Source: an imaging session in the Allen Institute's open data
# Two pictures that visual cortex identifies and the mouse overlooks

A mouse was earning liquid rewards by reporting whenever one picture replaced another. It did this reasonably well for six of the eight pictures. When either of the other two appeared, it behaved as though nothing had happened. Yet its primary visual cortex had registered them: the pattern of active neurons identified the incoming picture on every missed trial. What those two pictures lacked was bulk. They excited less than a third as many neurons as the others, perhaps because they were the only two that the mouse already knew well.

The same block of tissue held a second surprise. Its fastest neurons formed a thin sheet lying just 37 µm above its slowest. Pictures excited both sheets, but the slow one briefly dipped as the fast one began to fire.

## The circuit and the task

Primary visual cortex receives the eye's signals through the thalamus, mainly in layer 4. Layer 4 drives layers 2 and 3 above it, which project to other cortical areas, while layer 5 below sends output to much of the brain.

In this seven-month-old female mouse, excitatory and inhibitory neurons alike carried a fast calcium indicator, jGCaMP8s, concentrated in their cell bodies. A two-photon microscope followed 3,178 neurons in eight stacked planes, each 400 µm square, at nominal depths of 50 to 308 µm and about 11 times a second. Activity is given as the percentage change in fluorescence (ΔF/F). A response is the rise from just before a picture to 100–300 ms after its onset.

For an hour, natural pictures flashed for 250 ms, separated by 500 ms of grey. Each repeated for a while before another replaced it, and a prompt lick after the change earned a reward. There were 290 changes, and about 4% of flashes were left out. Five minutes of grey came before and after the task, and ten showings of a 30-second film ended the session. All measurements below come from this one session.

## Two pictures recruit few neurons

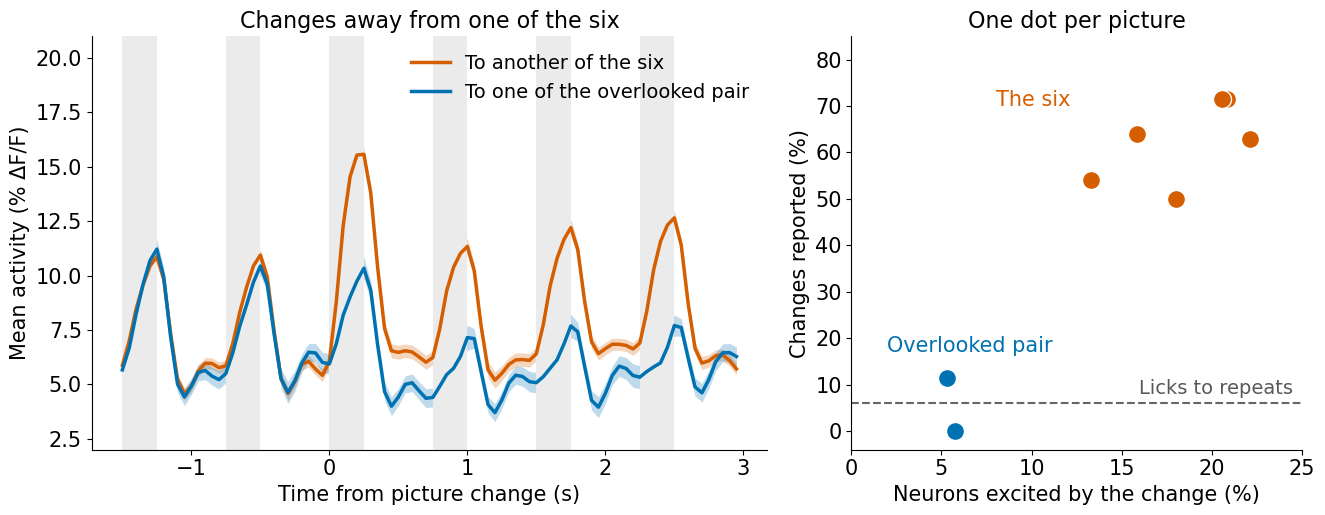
*Left: average activity of all neurons around a change; grey bars are flashes. Right: neurons recruited by each picture, against the mouse's success with it.*

Leaving aside five free rewards, the mouse reported 133 of 214 changes to six of the pictures (62%), typically after 0.43 s. It reported 4 of 71 changes to the remaining pair (6%), which is also how often it licked at an unchanged picture.

The neurons divided the pictures in the same way. Each of the six reliably excited 13–22% of cells when it arrived, and each of the pair only 5–6%. Averaged over all neurons, a change to one of the six evoked 8.7% ΔF/F and a change to one of the pair 2.8%. A routine repeat evoked 4.2% for the six and 0.9% for the pair. An overlooked picture therefore stirred the population more on arrival than on repetition, but no more than a routine repeat of the others.

Licking and reward did not create this difference, because it remained on missed trials alone (8.2% against 2.7%). It appeared in every plane, during both running and rest, and in the raw fluorescence before any correction for the glow of surrounding tissue.

Familiarity is the likely cause. As I recall the Allen Institute's design, these same two pictures are the ones carried over from the usual training set, while the other six are introduced later. In this task, familiar pictures are known to engage fewer neurons than novel ones (Garrett and colleagues, eLife, 2020). Long exposure may weaken excitatory synapses for a picture or strengthen the inhibition it recruits. However, I could not check this animal's history or inspect the pictures. The pair may simply offer little contrast to this patch of cortex.

## The pattern names the picture even when the mouse misses it

The weak responses were highly informative. A weighted sum of the neurons' early activity, fitted on other trials, identified the picture at all 290 changes, including all 67 missed changes to the pair. Chance was one in eight.

The cells also signalled that a change had occurred. On a scale where 0.5 is chance and 1 is perfect, a suitably weighted sum separated changes to the pair from repeats with a score of 0.89. The plain average of all neurons scored 0.45 for the pair, although it scored 0.88 for the six. It could partly tell the pair's arrival from the pair's own repeats (0.70), but not from the stronger repeats of the other pictures.

If the animal listens for a step up in activity, a weak picture should make the next change easier to notice. During the 46 minutes when the mouse worked steadily, it caught 45 of 48 changes from the pair to the six (94%), against 81 of 114 changes among the six (71%). Over the whole hour the figures were 79% and 56%. Responses to the incoming picture were equal in the two cases, at 8.6% and 8.5%. Eagerness after a lost reward is an unlikely cause, since false licks were no commoner while the pair was showing. The advantage was not unique to the pair, however: changes away from one of the six were caught 17 times out of 18.

Lopsided errors of this kind are expected if the memory of the last picture is held in temporarily weakened synapses, so that anything different produces a surge (Hu and colleagues, PLoS Computational Biology, 2021). That model also predicts false licks at the flash after an omission, and this mouse licked at 19% of those. My guess is that such a strategy breaks down when quiet, familiar pictures are mixed with strong, newer ones.

The surge in this patch, which sees only part of each picture, cannot account for the decision. Among the six, responses on hits and misses were similar (8.9% and 8.2%). The weakest of the six produced no step up when it replaced another of them, yet was reported 13 times out of 27. When responses were similar in size, at 3–6%, the mouse caught 21 of 41 changes to the six but only 2 of 30 to the pair. In the last seven minutes it reported just 2 of 30 changes to the six, while its neurons still responded at 7.9%. Whether to act was probably settled elsewhere.

## The fastest neurons lie directly above the slowest

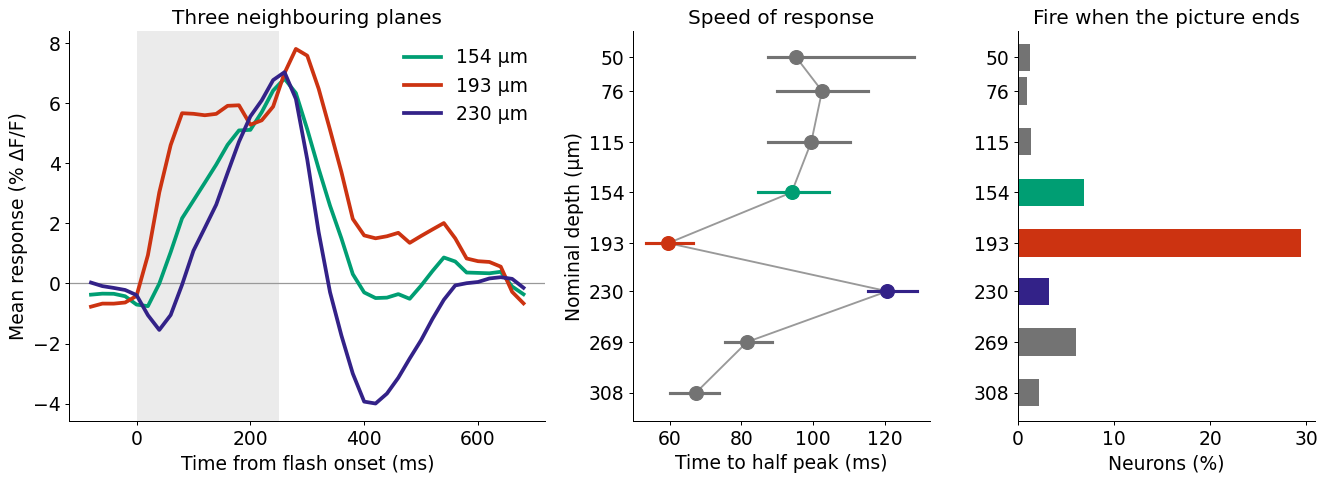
*Left: responses to repeats of the six; grey marks the flash. Middle: median timing of strongly responding cells, with 95% intervals. Right: cells with a fresh rise after a picture disappears.*

Timing did not change smoothly with depth. Neurons at 193 µm reached half their peak response in a median of 60 ms. Those in the four planes above took 94–102 ms. Neurons at 230 µm were the slowest of all, at 121 ms. Below them responses quickened again, to 82 and then 67 ms, nearly matching the fast sheet. The absolute times may be some 30 ms too short, but that error is common to all planes.

The fast sheet also marked the end of a picture. There, 29% of neurons rose afresh when at least one of the pictures disappeared, compared with 3.5% elsewhere. The slow sheet's activity dipped by about 1% ΔF/F as the fast sheet first fired, climbed late to a similar peak, and then fell 3.5% below baseline after the picture ended. This second dip extended to the two deeper planes, at 2.7% and 1.7%, but was slight or absent from the fast sheet upwards.

The order in which planes were scanned cannot produce this pattern. The fast sheet was imaged at the same instant as the 154 µm plane, which it led, and the slow sheet at the same instant as the 115 µm plane, which it trailed. The two sheets remained first and last for changes and repeats, during running and rest, and in both halves of the hour.

The sequence resembles layer 4, then upper layer 5, then a deeper part of layer 5 with its own thalamic input. Cell size partly fits: neurons were crowded and about 10.6 µm across from 115 to 230 µm, with no change between the two sheets, then sparser and 12–13 µm across in the two deepest planes. In whisker cortex, layer 4 suppresses layer 5 through fast inhibitory neurons (reviewed by Naka and Adesnik, Frontiers in Neural Circuits, 2016). A similar circuit could produce both dips.

These layer names are a guess. Layer 4 is usually found nearer 350 µm, so the tissue would have to be compressed or the depths understated. Crowded cell bodies did begin unusually high, by 76 µm. Also, trial-to-trial fluctuations in the two sheets were not opposed, as strong direct inhibition might predict. The sharp functional boundary is firmer than its explanation.

## Preference for change grows towards the surface

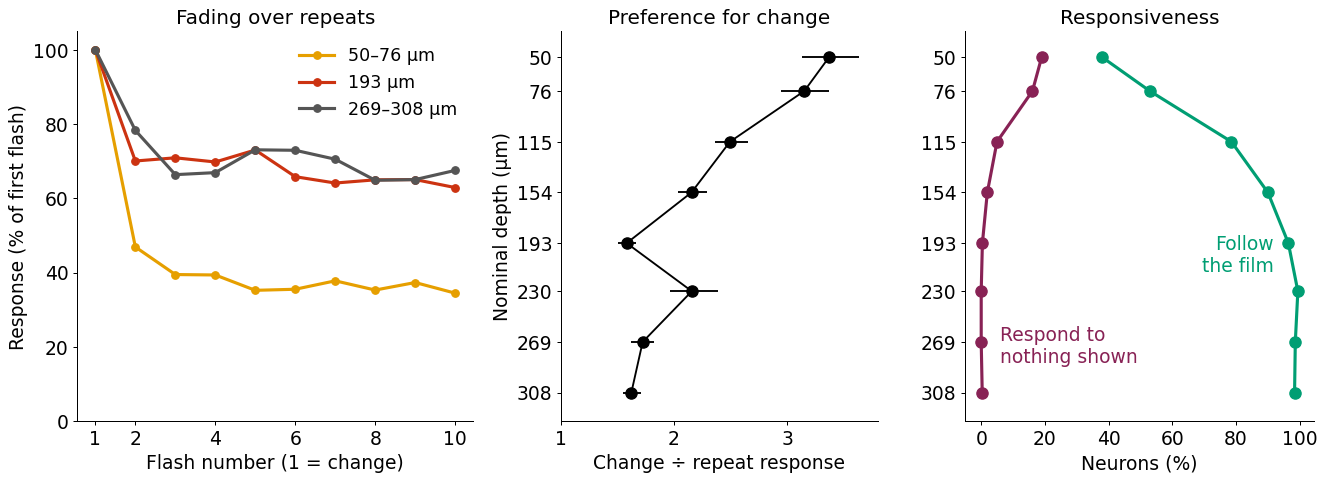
*Left: fading after missed changes to the six, when no reward intervened. Middle: response to a change divided by response to later repeats. Right: cells that followed the film, and cells that responded to nothing.*

Neurons at every depth answered a change to one of the six with a broadly similar average response, 7–10% ΔF/F. They differed in how much they discounted repetition. In the fast sheet, a change evoked 1.6 times the response to later repeats. The ratio climbed with each plane above it, to 2.2, 2.5, 3.2 and finally 3.4 at 50 µm. The slow sheet had a ratio of 2.2, and the two deepest planes 1.7 and 1.6.

Most of the fading took a single repeat. By the second flash, 750 ms after the first, neurons in the top two planes had fallen to 47% of their initial response, while the fast sheet kept 70%. By the tenth flash the figures were 35% and 63%. The gradient was present during running and rest and on unrewarded trials. It also held among individually responsive cells, whose ratio ran from 1.5 in the fast sheet to 3.1 at the top.

The upper neurons are thus unlikely merely to inherit their adaptation. Each relay through depressing synapses could remove more of a repeated signal, and a high firing threshold would exaggerate the loss. Feedback arriving near the surface might also boost changes. Either way, this piece of cortex carries two messages at once: the fast and deep cells chiefly report what is on the screen, and the top cells emphasise that it has just changed.

## Unresponsive neurons are almost all superficial

Very few neurons ignored everything. At least one picture excited 81% of them, another 9% were only suppressed by pictures, and 88% followed the film more consistently than chance. Of the cells that showed no response during the task, more than half followed the film.

Just 105 neurons (3%) responded to none of the pictures, omissions or film. They made up 17% of the top two planes, but only 3 of the 1,751 neurons at 193 µm and below. The film likewise engaged half of the neurons in the top two planes and 98% of those deeper cells. The top planes were among the dimmest, but the gradient persisted among cells of similar brightness. Silent cells may still have been harder to find in the deep planes.

A rise in responsiveness with depth is known from experiments with striped patterns (O'Herron and colleagues, eNeuro, 2020). Here it extends to natural scenes in a behaving animal. About half of the unresponsive cells showed signs of activity at other moments, so many may be waiting for a feature that was never shown. They were also dimmer than their neighbours, and weak responses could have escaped notice. A high threshold would explain both the silence of some superficial cells and the preference of others for change.

## Cells that fill a gap keep firing when the flashes stop

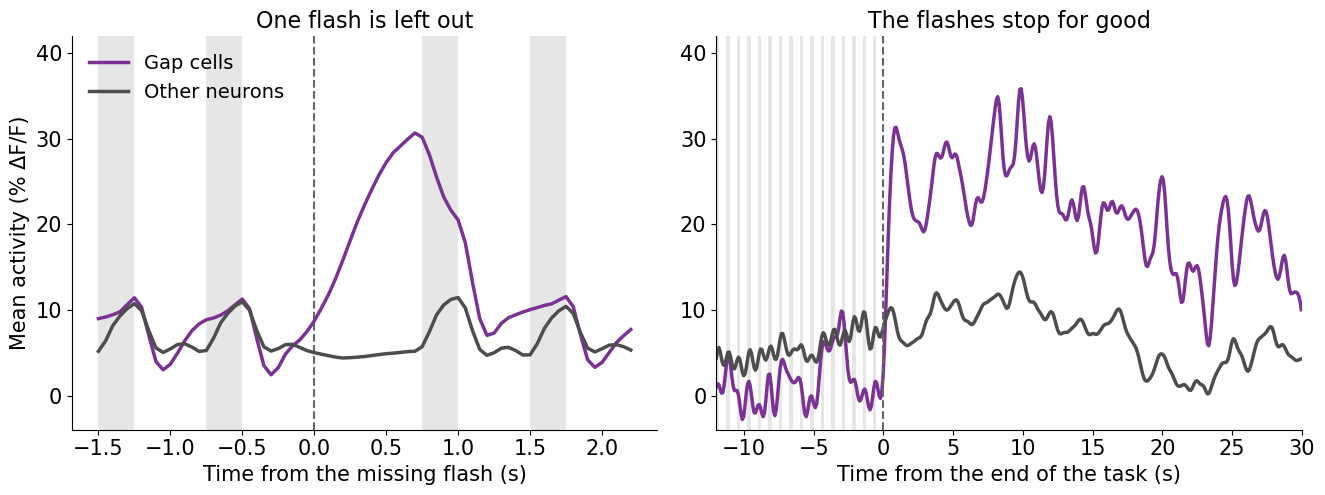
*The 285 gap cells identified from half of the omissions, shown on the other half (left) and at the single moment when the task ended (right).*

When a flash was left out, 14% of neurons increased their activity and 11% decreased it. The rising cells, here called gap cells, climbed by an average of 18% ΔF/F until the next picture cut them off. They made up 21% of the three deepest planes and 10% of the planes from 76 to 193 µm. They were also common, at 22%, among the few cells at 50 µm. They rose equally during running and rest, and the mouse started licking during fewer than 2% of omissions.

Such cells could be signalling a broken expectation, but two observations favour something simpler. First, 90% of them were already rising at the end of an ordinary grey interval, against about half of other neurons. An omission let that rise continue. Second, when the flashes stopped for good, gap cells stayed active. They averaged 25% ΔF/F from 2 to 10 seconds afterwards and 17% over the next 20 seconds, compared with 8% over the task's last ten minutes and 2% in its final seconds. Other neurons changed much less. The mouse broke into a run at that moment, but other running starts lifted gap cells only to about 9%.

Each flash probably leaves behind a wave of inhibition from which these cells recover if given time. A slowly fading surprise signal is not excluded. Omission ramps are known in inhibitory neurons that express the peptide VIP, chiefly with familiar pictures (Garrett and colleagues, 2020), and some gap cells may be of that type. One neuron in seven is too many for so rare a class, so other types probably take part.

## An hour barely narrows the divide, but running does

Responses to changes to the six shrank by about a fifth between the first and last ten minutes, from 10% to 8% ΔF/F. The pair's response had no steady trend: it began at 5%, fell below 1% in mid-session, when the mouse mostly rested, and recovered to 4%. More than 500 flashes of each picture did not bring the six down to the level of the pair. If the divide reflects familiarity, it takes longer than one session to form. Even the modest decline need not be learning, because overall brightness drifted by up to 12% and average running speed rose from 5 to 22 cm/s.

Running mattered more for the weak pictures. Changes to the six evoked about the same response at rest and on the move (9.0% and 8.4%). Changes to the pair evoked about 1% at rest and 4% during running. After allowing for time in the session, running added 2.3 points to the pair's response, with a wide uncertainty of 0.6 to 4.5, and nothing detectable to that of the six. One guess is that novelty and movement relieve the same inhibition, leaving running little to add for a new picture.

Running also altered which cells responded. A picture's average pattern across neurons correlated at about 0.9 between separate sets of trials in the same state, but at only 0.57 between running and rest. During running alone, patterns from the first and last 20 minutes correlated at 0.68. The focal plane drifted by no more than 3 µm, but shifts of gaze or pupil size could contribute to both effects.

## Neighbours share little

Although depth strongly shaped how a neuron responded, sideways position said little about which picture it preferred. Responsive cells 15–30 µm apart in one plane shared a favourite among the six 19% of the time, against 17% for cells more than 200 µm apart. Their trial-to-trial fluctuations correlated at just 0.023, falling to 0.011 at the longer distance, though measurement noise dilutes both figures.

The faint resemblance between neighbours extended through the depth of the tissue. Picture preferences correlated at 0.025 for neighbours in one plane, and at 0.018 for cells within 30 µm of the same vertical line but at least two planes apart. Shuffled positions gave zero, with a spread of 0.002. The stacked cells are too far apart to be one neuron seen twice. In both cases the likeness vanished beyond about 200 µm sideways. Nearby cells probably resemble each other because they view the same part of the picture, while drawing on different inputs to select features within it.

Across thousands of cells, even weakly shared fluctuations add up: the population average varied about five times as widely as it would if the cells were independent. The pattern was robust nonetheless. A hundred neurons drawn at random identified the overlooked pictures on 93% of changes. This small patch held ample evidence about the pictures that the mouse missed, and why the animal did not act on it remains open.

